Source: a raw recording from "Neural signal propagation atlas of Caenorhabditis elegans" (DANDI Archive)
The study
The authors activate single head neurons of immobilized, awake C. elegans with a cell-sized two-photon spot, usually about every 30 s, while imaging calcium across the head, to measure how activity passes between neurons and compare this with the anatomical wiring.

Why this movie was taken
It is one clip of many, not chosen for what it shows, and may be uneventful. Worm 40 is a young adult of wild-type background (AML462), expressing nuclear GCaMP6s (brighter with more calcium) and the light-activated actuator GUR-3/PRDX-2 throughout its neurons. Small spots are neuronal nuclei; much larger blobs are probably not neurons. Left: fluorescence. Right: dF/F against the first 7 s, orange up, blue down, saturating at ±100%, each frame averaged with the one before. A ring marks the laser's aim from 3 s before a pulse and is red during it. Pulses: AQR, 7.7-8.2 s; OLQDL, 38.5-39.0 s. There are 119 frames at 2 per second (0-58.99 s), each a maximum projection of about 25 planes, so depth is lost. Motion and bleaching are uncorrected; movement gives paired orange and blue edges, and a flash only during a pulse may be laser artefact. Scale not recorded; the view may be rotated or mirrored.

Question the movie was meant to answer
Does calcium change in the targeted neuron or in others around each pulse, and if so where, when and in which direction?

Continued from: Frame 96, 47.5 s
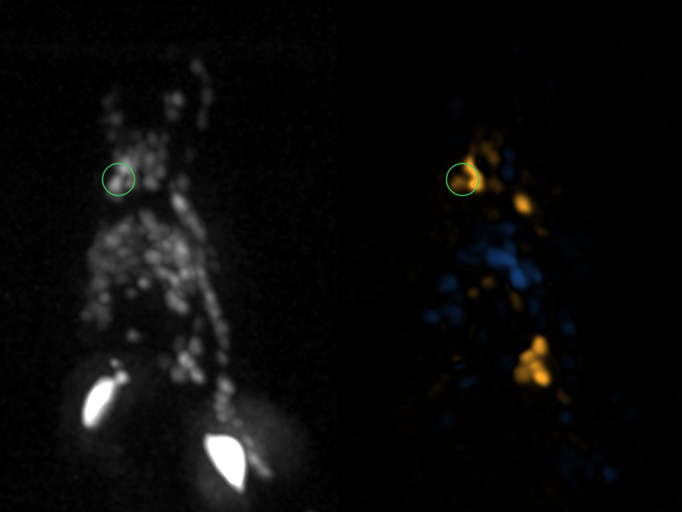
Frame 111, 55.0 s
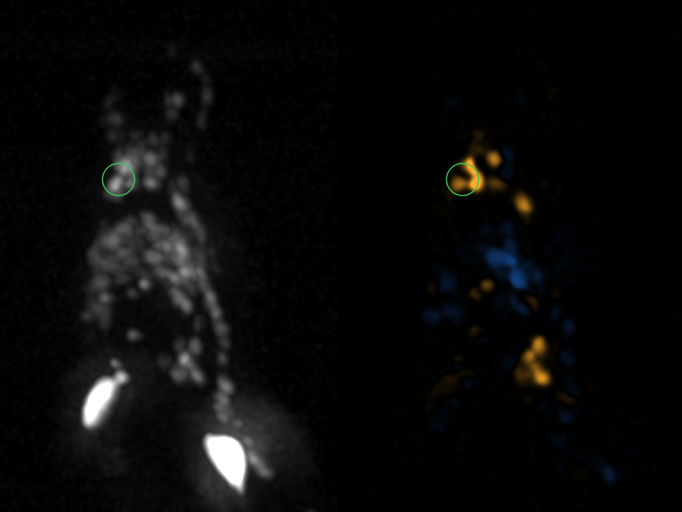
OLQDL's neighbourhood now holds a sustained calcium rise, which strengthens the case for a delayed response. The target and its inner-edge neighbour strengthen until about 50.0 s, when the neighbour exceeds 3 times baseline, then stay near a plateau through 55.0 s, 16 s after the pulse. Continued peroxide signalling or depolarization could balance clearance. The cells most active now differ from those of the earlier bout, but with one trial a spontaneous event remains possible.

A compact nucleus farther inside the anterior ganglion becomes distinct by 50.0 s and stays raised at about twice baseline, making it a new candidate follower. By contrast, the nucleus at the front of the lateral file peaks around 50-51 s and is dimmer by 55.0 s, so its calcium is probably clearing while the target's stays high.

AQR's cluster fades gradually and unevenly, as expected if clearance now exceeds entry at different rates between cells. The middle-ganglion dimming stays with much the same nuclei, which have fallen below half their starting brightness. Nuclei of the trailing chain and lateral clusters have lost less than a tenth, so general bleaching cannot explain it and lowered calcium is the more plausible reading, though a change in depth is not excluded. It predates OLQDL's pulse.

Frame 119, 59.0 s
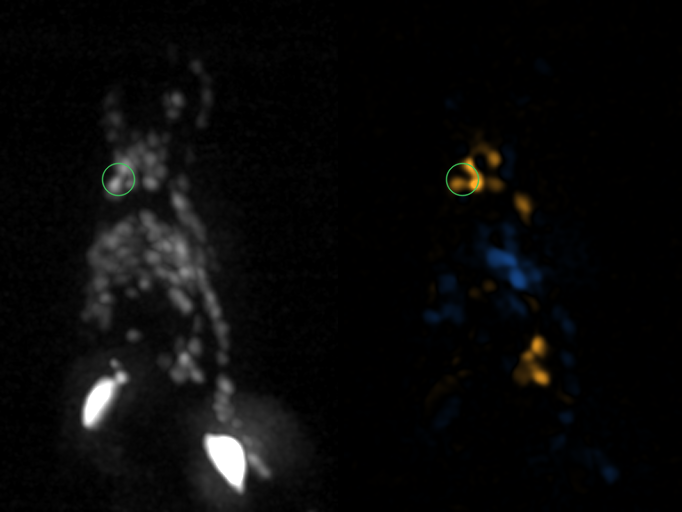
OLQDL's neighbourhood keeps its calcium high to the end of the clip, about 20 s after the pulse. The target holds its level and its inner-edge neighbour eases only slightly from over 3 times baseline, so entry still nearly balances clearance, and the compact nucleus farther inside the anterior ganglion stays raised with them. Its shared plateau keeps it a possible follower, but a common spontaneous bout would look the same.

The nucleus at the front of the lateral file continues its slow decline, consistent with calcium being cleared there. AQR's cluster remains raised about 51 s after its pulse, but at about 1.7 times baseline against 2.6 at its height. AQR itself, near 1.7 times, has cleared more than its anterior and posterior neighbours, which stay above twice baseline.

The dimmed middle-ganglion nuclei, now below 40% of their starting brightness, stay the same through the tissue's shifts while nuclei elsewhere lose at most about a tenth. Lowered calcium is therefore likelier than bleaching, though a slow change in depth remains possible, with no new step to link it to OLQDL. AQR, and probably the cells at OLQDL's target, therefore show delayed, prolonged rises, but one trial each cannot establish transmission to other neurons.

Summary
Worm head neurons signal through graded potentials, synapses, gap junctions and neuropeptides; depolarization admits calcium, which brightens nuclear GCaMP6s. In other work, peroxide signalling through PRDX-2 and GUR-3 excites neurons (PMC9521893). Here, the first AQR glow (8.0 s) vanished in the next raw frame and was mostly laser light. AQR's calcium then rose from about 10 s, reached about 3.7 times baseline by 16 s and declined slowly to about 1.7 times at 59.0 s. Its neighbours strengthened from 14.5 s; the posterior one peaked later, near 22-25 s. A compact anterior nucleus rose by 13.5 s and returned to baseline by about 36 s. An elongated nucleus behind the middle ganglia rose from about 16 s to 1.8 times and was back by about 44 s, with movement superimposed. The opposite anterior group rose from about 17-18 s.

That group, which contains OLQDL's target, still held its plateau at the second pulse. After a flash confined to the pulse it declined. From about 42.5 s a nucleus at the target's inner edge, quiet in the first bout, rose to over 3 times baseline by 50 s and stayed high, and the centre recovered from about 47.5 s. A nucleus at the front of the lateral file rose from the same moment and peaked near 50 s. Brief tissue shifts recurred throughout.

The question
Partly answered. Calcium rises in AQR's cluster, clearly after the laser is off (10.0-16.0 s, still visible at 32.0 and 59.0 s). At OLQDL's target it probably rises late (42.5-50.0 s), but the strongest riser sits at the edge of the aim, and the group's earlier activity leaves a neighbour's response or a spontaneous bout possible. In three other worms of this dataset, four of five targets likewise flash only during the pulse, then rise 1 to 4 s later and stay raised, so the delay is typical of this stimulus.

Candidate upward followers are AQR's neighbours (14.5-16.0 s), the compact anterior nucleus (13.5 s), the elongated nucleus (16-26 s) and the opposite anterior group (18-20 s). After OLQDL's pulse they are the front lateral-file nucleus (42.5-50.0 s) and a compact inner anterior nucleus (distinct by 50.0 s). Some of the brightest middle-ganglion nuclei fall below 40% of their starting brightness. One began before the first pulse and none steps clearly with a pulse, so this is not shown to be inhibition. Single trials with movement and unidentified nuclei cannot establish transmission.

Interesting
1. AQR's cluster stays active for about 50 s after a half-second pulse, and its nuclei peak and fade at different times. Peroxide may persist, or neighbours may sustain one another. I am confident of the persistence, not of its cause. Repeat the pulse in unc-31 (dense-core vesicle release) and innexin mutants, and with GUR-3/PRDX-2 in AQR alone.

2. The anterior group at OLQDL's target is active in two bouts, about 18-40 s and from 42.5 s, led by different nuclei. The first may follow AQR and the second OLQDL's own pulse, rather than one slow rhythm repeating. Confidence is high that the leading nuclei differ, low on the causes. Record several minutes without stimulation, then pulse at random times, with each nucleus identified.

3. The brightest middle-ganglion nuclei at 0.0 s fade through the clip, while the trailing chain and lateral clusters lose at most about a tenth. Neurons active at the start may be falling silent, perhaps in a change of network state. Confidence is high that the loss is lasting and not uniform bleaching, moderate that it is calcium. A calcium-insensitive red nuclear marker, with tracking in depth, would separate calcium from displacement.

